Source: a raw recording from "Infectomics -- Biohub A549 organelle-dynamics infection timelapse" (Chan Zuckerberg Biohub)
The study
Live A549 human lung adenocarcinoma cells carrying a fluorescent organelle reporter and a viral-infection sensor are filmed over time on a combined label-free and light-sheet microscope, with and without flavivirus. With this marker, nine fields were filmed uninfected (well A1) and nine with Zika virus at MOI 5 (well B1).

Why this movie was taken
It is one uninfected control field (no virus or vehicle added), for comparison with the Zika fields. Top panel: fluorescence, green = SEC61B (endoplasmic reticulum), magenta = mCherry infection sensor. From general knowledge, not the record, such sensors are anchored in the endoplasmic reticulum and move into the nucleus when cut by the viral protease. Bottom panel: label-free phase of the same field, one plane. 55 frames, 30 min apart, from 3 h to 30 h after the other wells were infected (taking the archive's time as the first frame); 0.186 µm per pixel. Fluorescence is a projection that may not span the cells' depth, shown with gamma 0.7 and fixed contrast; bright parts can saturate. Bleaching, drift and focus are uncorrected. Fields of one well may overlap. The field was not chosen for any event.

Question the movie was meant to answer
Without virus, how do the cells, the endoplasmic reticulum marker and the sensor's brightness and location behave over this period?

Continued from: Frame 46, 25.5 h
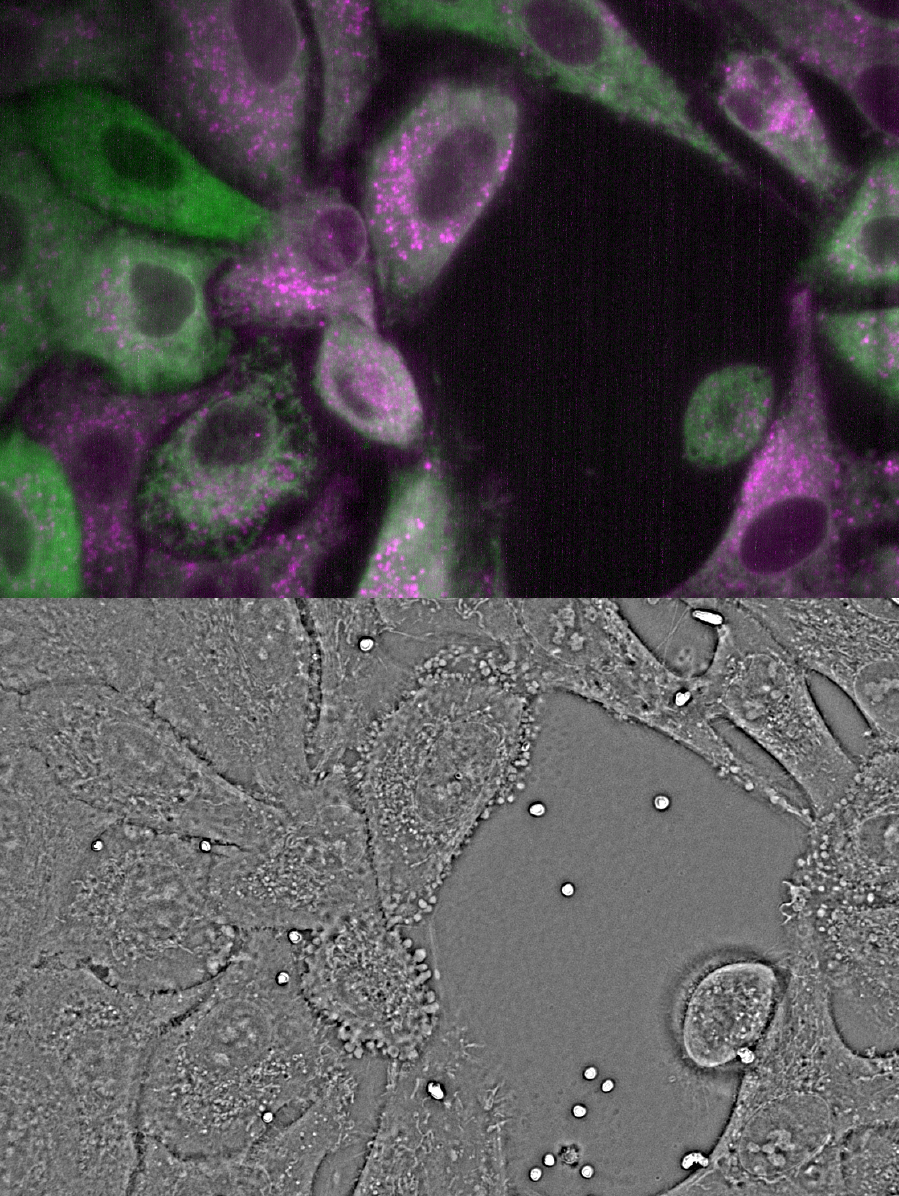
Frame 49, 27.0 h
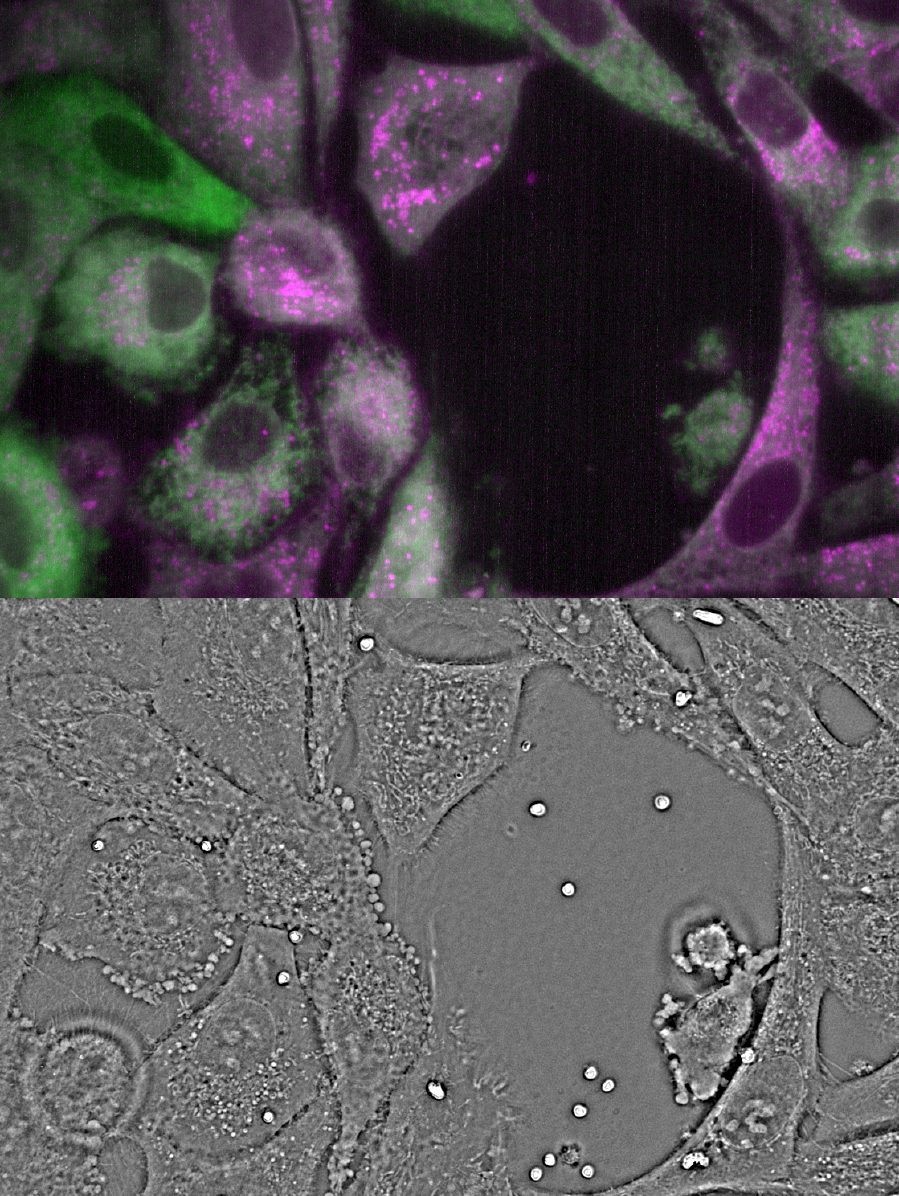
The isolated cell finally leaves its compact state: it stays smooth and round through 26.0 and 26.5 h, then by 27.0 h becomes two unequal SEC61B-positive bodies with blebbing margins. Rounding followed by separation suits a late, asymmetric division with respreading, but neither body shows a clear nucleus, so apoptotic fragmentation remains possible.

A weakly SEC61B-positive cell within the sheet rounds abruptly after 26.5 h, baring fibre-streaked substrate as its nuclear outline disappears, probably mitotic entry. The large gap-edge cell also loses its SEC61B rim by 27.0 h while pulling its margins inward. This suggests envelope breakdown before full rounding, and sensor does not fill its ill-defined ER-poor centre.

The contracted second-division daughter stays thick and ringed by blebs through 26.5 h, hiding its nucleus, then respreads by 27.0 h. Its nucleus reappears at the same end as before, with ER and puncta still filling the other, and there is no sister. This favours a transient contraction over mitosis. The fifth mitotic cell smooths its lobed nucleus into an oval with nucleoli, while puncta remain outside and nuclear tint stays baseline.

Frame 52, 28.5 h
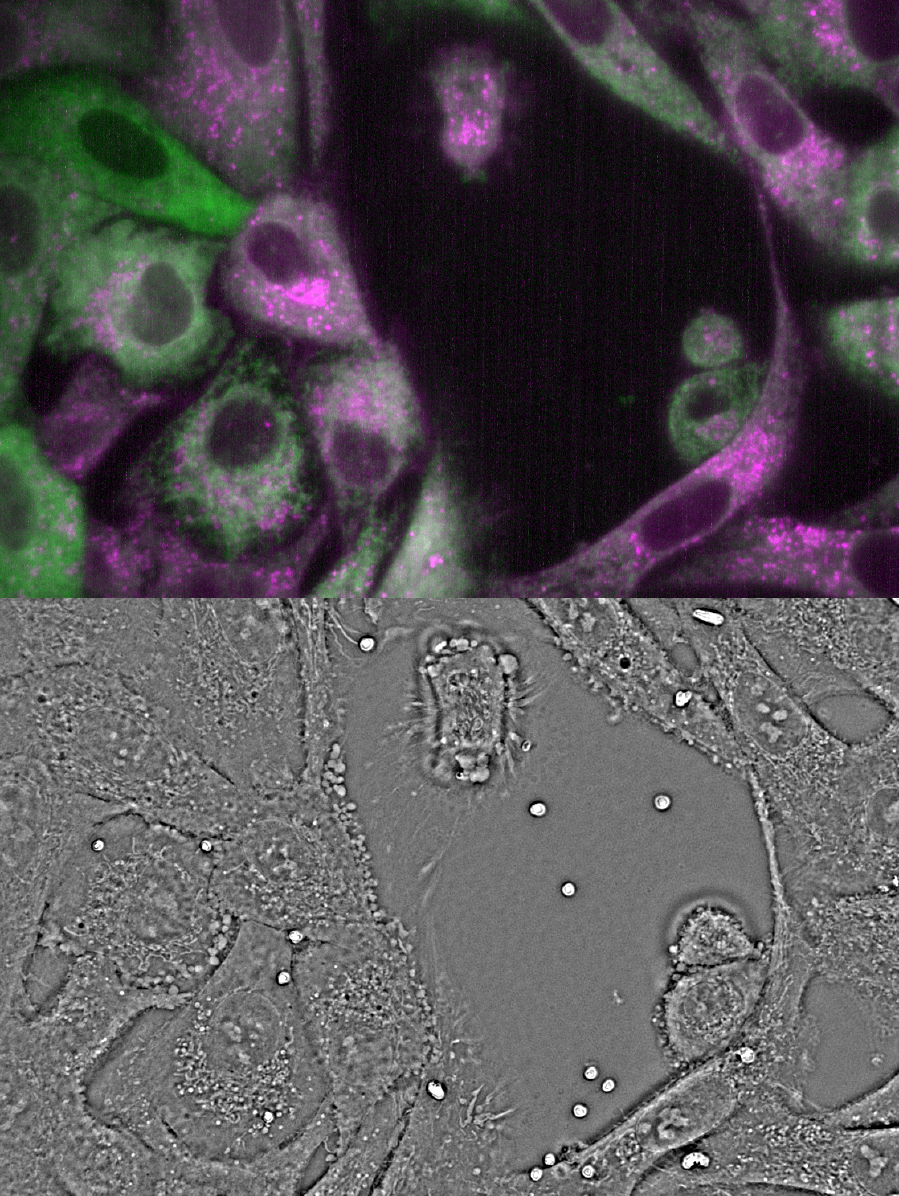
The isolated cell's two bodies now look more like living daughters than apoptotic fragments. Their extended SEC61B-positive blebs are withdrawn by 27.5 h, though smaller blebs persist around both. The larger body already has an SEC61B-poor nuclear area at 27.5 h and keeps it, with sensor puncta beside it. The smaller one enlarges sharply between 27.0 and 27.5 h, so part of the earlier inequality was transient; it stays round without a clear nucleus, and may be thick and out of the imaged depth, or lack a nucleus.

Two other suspected mitoses gain support. The rounded cell within the sheet becomes two bodies by 27.5 h, which flatten into the bared space over the next hour. The large gap-edge cell is fully round on retraction fibres at 27.5 and 28.0 h, then elongates by 28.5 h with blebs at both ends. This fits anaphase, when polar cortex relaxes as the equator contracts [PMC8490981], but separation is not yet visible. Its sensor stays largely punctate.

The respread second-division daughter has a nucleus of about the same area as before its contraction, supporting contraction without division.

The sensor-rich migrating cell thins its upper extension to a narrow strand while its nucleus advances the other way, suggesting trailing-edge withdrawal. Interphase nuclei show no cleavage-like sensor filling.

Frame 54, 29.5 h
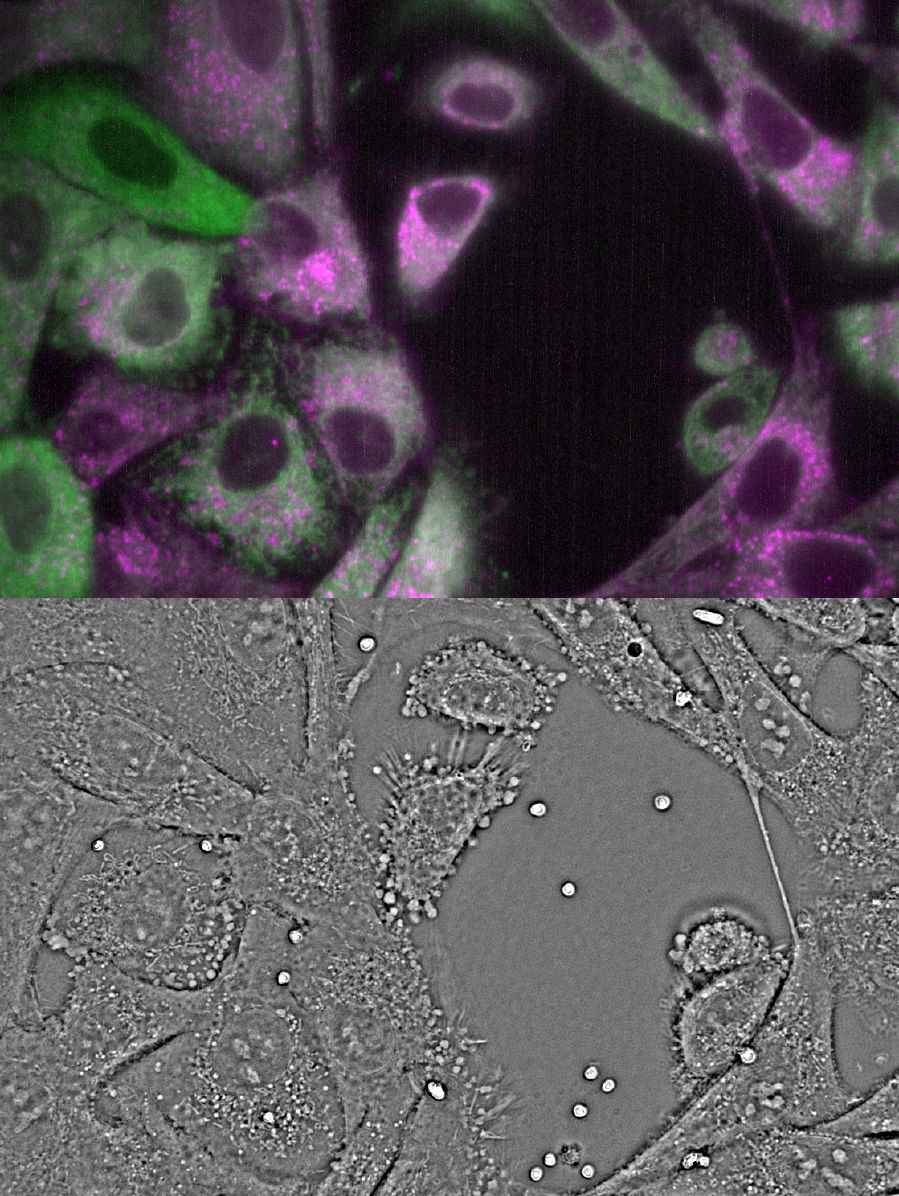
The large gap-edge cell completes division: by 29.0 h two separate daughters lie across bare substrate from each other, which confirms the suspected anaphase. Their nuclear envelopes are already re-formed, and by 29.5 h the nuclei are sharply outlined. In the daughter nearer the sheet, sensor puncta first ring the nucleus, then collect mostly on the side away from the sister, repeating the post-mitotic polarity seen earlier. Fibres still reach toward the sister, probably retraction fibres guiding respreading. Bright perinuclear sensor surrounds both nuclei without filling them, so even this sensor-rich cell shows no cleavage-like signal after open mitosis.

Another cell, at the field edge beyond the fifth mitotic cell, retracts by 29.0 h across fibre-streaked substrate and by 29.5 h is a dense, partly hidden body with blebs at its margin, probably mitotic.

The migrating cell's upper extension thins to a taut thread, but its nucleus now rounds and moves back toward it. My trailing-edge reading is therefore less secure; relaxing tension may recentre the nucleus.

The isolated cell's larger daughter elongates and keeps its nuclear area. The smaller stays round, remains ringed by blebs and shows no clear nucleus, leaving its viability uncertain.

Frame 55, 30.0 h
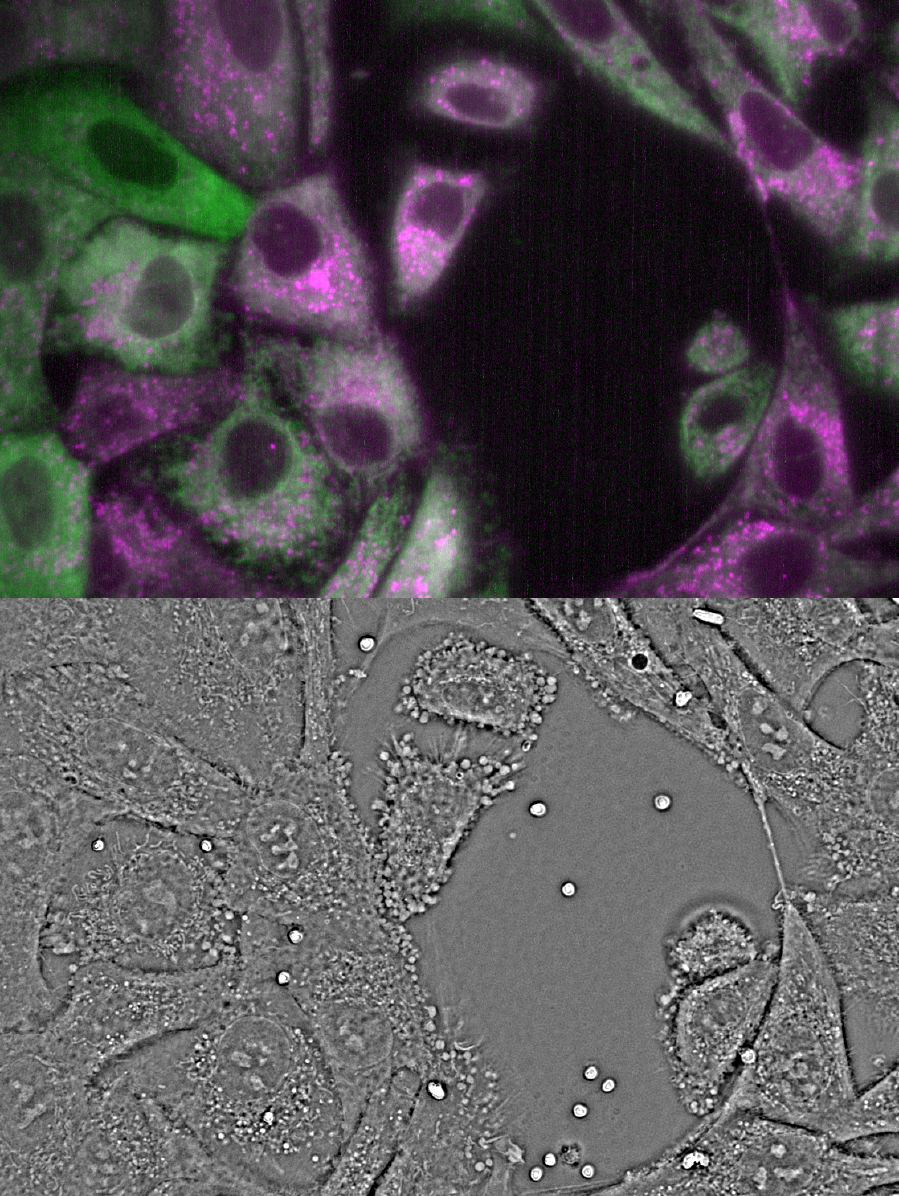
The migrating cell reverses its apparent withdrawal. Its SEC61B-positive cytoplasm now tapers up into the base of the thread, which has shortened but still holds, while the nucleus becomes an upright oval in line with it. My trailing-edge reading therefore fails for this interval: tension along the thread probably draws cytoplasm upward and aligns the nucleus, or the cell is repolarizing toward its old attachment.

The new daughter nearer the sheet holds its post-mitotic polarity without sharpening it: about two thirds of its sensor stays beyond the nucleus, away from the sister, but a rim of puncta remains on the sister-facing side. Fibres between the sisters look fewer and shorter as both keep blebbing margins, so respreading is incomplete.

The retracted cell at the field edge has spread again, with a small, ER-bounded nucleus and puncta clustered beside it, supporting mitotic exit, although no sister is visible.

The isolated cell's larger daughter keeps a bean-shaped nucleus with puncta in its dent, probably a centrosomal cluster. The smaller becomes more angular but still shows no nucleus.

Interphase nuclei show no sensor filling as the movie ends, with nuclear signal still about half that of the surrounding cytoplasm. Without virus, then, growth and repeated divisions changed puncta position and brightness without a clear cleavage-like signal.

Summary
These A549 cells remained a living, dividing sheet whose ER, marked by SEC61B, followed the cell cycle. In interphase it rimmed nuclei and spread outward. In mitosis it withdrew from the margin and surrounded the chromosome area, then rebuilt envelopes within about half an hour. Clear divisions occurred at 3.0–3.5, 6.5–7.0, 16–17 and 27–29 h (two cells in the last period). Other probable mitoses, several cut by the field edge, came at 6.0, 17.5–19, 23–24, 24–25.5 and 29–30 h. Sensor puncta, possibly lysosomes or aggregates, passed to daughters and often gathered away from the sister, probably near centrosomes.

Between divisions, cells remodelled their interiors. One daughter's nucleus folded and unfolded repeatedly from 4.5 to 16 h, and another daughter nearly reversed its nucleus–ER axis from 8 to 11 h. That daughter's sister contracted into a blebbing body at 25.5–26.5 h and respread without dividing. From 22.5 h a sensor-rich cell migrated into the gap, then changed course. The long-undivided isolated cell rounded at 25–26.5 h and became two bodies by 27 h, probably a division, the smaller without a visible nucleus.

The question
The movie answers location well for this field and brightness only partly. SEC61B stayed on ER and nuclear envelopes, reorganizing at mitosis. The sensor stayed outside nuclei: the median interphase nucleus held 0.4–0.6 of its surrounding cytoplasmic sensor signal from 3 to 30 h, through growth and division, whereas the same measure in one Zika field passed 1 by 12.5 h and 2 by 20.5 h.

Brightness drifted without virus. Displayed SEC61B signal fell by about half from 3.0 to 17.5 h, then partly recovered by 26.5 h; the isolated cell lost half of its signal by 13.5 h, mostly early rather than late. Displayed sensor signal fell and rose too, ending above its start. Shared steps, such as the fall at 11.0 h and the sharpening at 24.5 h, appeared in both markers and in another uninfected field, so illumination, depth or focus contributed. The sensor-to-SEC61B ratio nevertheless rose about twofold in both uninfected fields, from SEC61B bleaching, sensor accumulation or both. Total brightness, or its ratio to SEC61B, is therefore a poor infection readout; nuclear-to-cytoplasmic ratio is safer. Few fields of one well cannot establish a false-positive rate.

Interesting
1. The lower first-division daughter re-formed a lobed nucleus (4.5 h) that smoothed, cleft, pinched at 12.0 h and smoothed again by 16 h. Imperfect reassembly may leave a flexible fold. The shape cycle is clear; its cause is uncertain. Chromatin, lamin and centromere markers in three dimensions, with myosin inhibition, could separate missegregation from cytoskeletal pressure.

2. Daughters began as mirror images (7.5 h), then turned their nucleus–ER axes at different times (8–12 h). Centrosome repositioning during respreading could explain this. I am fairly confident of the turning, not the mechanism; centrosome and microtubule labels with acute dynein inhibition would test it.

3. Bleb-like bodies lined non-dividing cells' borders from about 14 h, and blebbed margins later spread to the gap edge, including the large gap-edge cell at 25.5 h, before it divided, and the sheet at 30.0 h. A second uninfected field also became blebbed in its second half. Mitotic cells explain only some. Light stress, ageing medium or altered contractility are possible; confidence is moderate. Unilluminated wells, reduced light dose and fresh medium would distinguish these.

